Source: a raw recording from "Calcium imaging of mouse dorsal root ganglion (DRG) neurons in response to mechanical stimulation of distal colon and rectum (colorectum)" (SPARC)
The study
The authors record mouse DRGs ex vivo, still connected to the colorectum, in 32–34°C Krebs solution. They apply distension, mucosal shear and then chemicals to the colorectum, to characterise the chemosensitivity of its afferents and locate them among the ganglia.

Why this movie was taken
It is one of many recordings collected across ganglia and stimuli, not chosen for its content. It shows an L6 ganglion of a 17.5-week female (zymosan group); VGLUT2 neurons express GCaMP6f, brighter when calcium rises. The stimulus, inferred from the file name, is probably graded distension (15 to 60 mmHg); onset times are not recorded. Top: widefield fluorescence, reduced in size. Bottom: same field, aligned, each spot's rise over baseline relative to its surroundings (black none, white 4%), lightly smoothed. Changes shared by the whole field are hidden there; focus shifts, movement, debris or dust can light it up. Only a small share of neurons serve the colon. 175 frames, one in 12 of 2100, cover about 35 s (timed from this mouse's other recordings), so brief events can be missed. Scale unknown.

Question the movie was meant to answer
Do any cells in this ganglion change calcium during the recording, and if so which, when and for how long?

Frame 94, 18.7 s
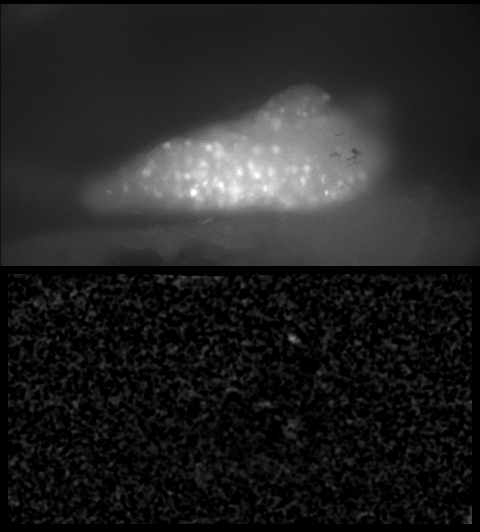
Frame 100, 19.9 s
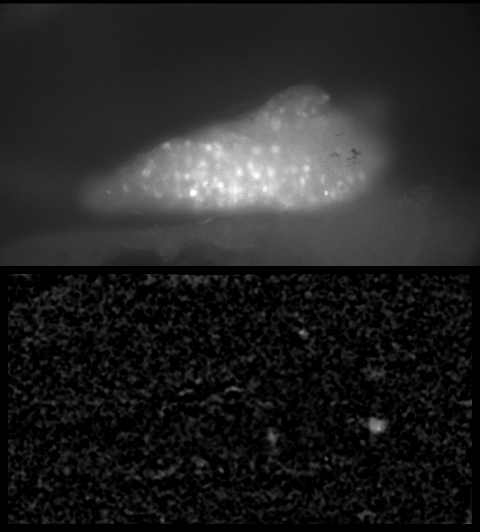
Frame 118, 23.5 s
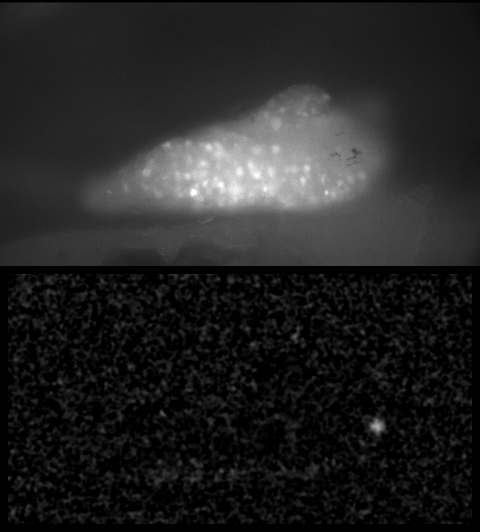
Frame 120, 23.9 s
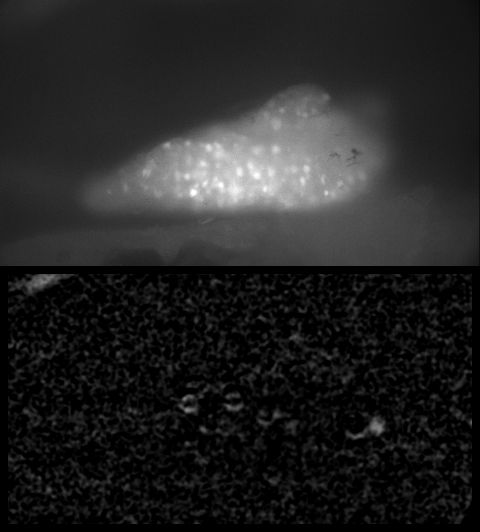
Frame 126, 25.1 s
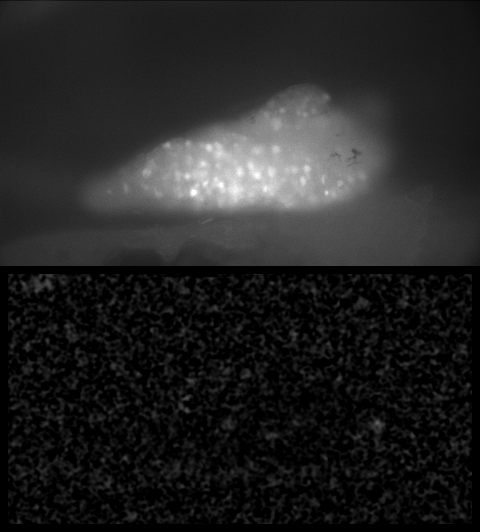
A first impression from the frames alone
Graded, sustained far-end signal that builds slowly and outlasts each return: candidate slowly adapting stretch-sensitive neuron at depth. The signal is about 1-1.5% in the second displacement, 3-3.5% in the third and 4% in the fourth. In the third it takes about 1 s to build although the jump is complete within one step, then holds without clear adaptation. It fades over 1-2 s after the tissue has returned, while displacement features vanish at once. A pressure-coding afferent would do this. Displacement grows with the steps too, and no soma is visible, so movement of debris or a slow focus change remains possible.

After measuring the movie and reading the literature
One blurred, probable nerve cell follows colon distension
In one recording, a blurred spot at one end of a mouse sensory ganglion brightened slowly in three of four probable colon-distension steps, more with each step, and faded slowly afterwards, which suits an out-of-focus nerve cell better than tissue movement, but the pattern was clear in only two of six recordings of that ganglion and the spot also changed without a stimulus.

What is missing comes first: no calcium-insensitive channel, nerve block, full-rate stack or randomised step order exists here, so a neuronal cause cannot be proved.

The first reader's spot is real. In the deposited fluorescence a round, purely positive spot sits near x=377, y=160, beyond the dark debris. Its plateaus are 0.24, 1.39, 3.01 and 3.68% over four epochs of about 5 s, against noise of 0.21%. In 3 of 4 steps it is the strongest feature among 969 positions; step 1 is within background. The order survives unregistered frames and other annuli, so alignment and panel smoothing did not create it. Keeping one frame in 12 limits the timing to about 0.2 s but cannot create a rise of 0.8 s.

Is it movement? The ganglion jumps at once and creeps back, whereas the spot climbs over about 0.8 s and decays over 1 to 2.2 s depending on the model. Position and sharpness alone explain 84% of variance, instantaneous step terms raise that to 92%, slow ones to 96.5%. In first-layer shear, 1.94 px of displacement goes with about 2.7%, against 0.25% for 2.43 px in step 1.

Several results go the other way. Local sharpness near the debris is graded with step, and a neighbouring spot shows graded but near-instant rises, so focus can make graded spots here; only the slow kinetics and the mismatch across stimuli separate this one. Step timing beats every circular shift, but barely (0.960 against 0.946). In second-layer distension the spot starts high and falls by 2.35%, mostly before the tissue returns, then responds weakly (0.22, 0.11, 0.78, 1.12%). The third layer shows nothing above controls. Overall, 2 of 6 recordings are clear and 3 of 12 distension steps.

The best reading is one out-of-focus sensory neuron (about 0.82), probably driven by the colorectum (about 0.62), otherwise active on its own. 'Slowly adapting stretch-sensitive' is only partly supported: indicator kinetics could hide adaptation, and flow goes with the signal too.

This would be ordinary for the preparation. PMC7991386 uses the same 5 s steps and describes cells that skip 15 mmHg and cells that respond to flow and every pressure; PMC6513768 reports 791 such afferents, 90.8% in L6. Response above step 1 plus flow fits neither class strictly, but blur could hide a small first response. The paper's 3%-in-200 ms criterion is not met here (1.0% per kept frame). Pressures, depth and target are inferred.

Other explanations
1. Neuron active on its own and coinciding with steps (about 20%). For: Lyr2 start-up elevation and fall; circular-shift margin is small (0.960 against 0.946). Against: rises begin with 3 of 3 steps (2-4), decays follow 3 of 3 returns, and Lyr1 shear onset and offset both match.

2. Slow local focus change (about 13%). For: blurred spot; local sharpness graded with step; a nearby spot at the same end is graded in three movies. Against: that neighbour is near-instant (fitted tau 0.02 s on, 0.2 s off) while this spot is slow; equal local sharpness change goes with 1.17% and 2.7%; Lyr2 fall without a focus trend. Not excludable without a second channel.

3. Lateral movement, debris or camera-fixed shading sliding under stabilised tissue (about 5%). For: amplitude grows with displacement. Against: displacement is immediate and creeps back; no dipole; unchanged without registration and with one-sided annuli.

4. Drive by tugging on the nerve or ganglion instead of the colon wall: inside the stimulus-driven share, not separable here.

5. After-discharge or slow indicator decay as the cause of the tail: not separable here.

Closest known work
PMC7991386 (opened): nearest. Same preparation, steps, indicator and class scheme. Differs: no rise or decay times for distension responses in the text read; not this mouse.

PMC6513768, Guo et al. 2019 (opened, passages): 791 colorectal afferents, 90.8% in L6, four classes, traces to graded 5 s distension (Figure 3B by caption). Same response type. Differs: in the passages read, no class responding above the first step and also to shear.

PMC3791392 (abstract opening only): stretch-activated firing of spinal afferent endings in mouse colon; recorded at the endings.

Left as new: at most one cell's measured time course and a combination of responses that fits neither class strictly, unproven.

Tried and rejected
- Whole-field displacement as cause: disfavoured by timing, shear comparison and nested regression.
- Debris: separate crescent.
- Lower-panel averaging or alignment: spot present in unsmoothed, unregistered top-panel frames.
- My earlier statements that no neighbouring spot behaves similarly and that the Lyr2 fall happens wholly while tissue is still: too strong. A neighbour is graded but near-instant; most, not all, of the fall precedes the return.
- First Lyr3 position wrong, corrected by local matching.
- First peak search returned border artefacts, not used.
- The spot at x=378, y=106 was not counted as a replicate; calcium there is undecided.

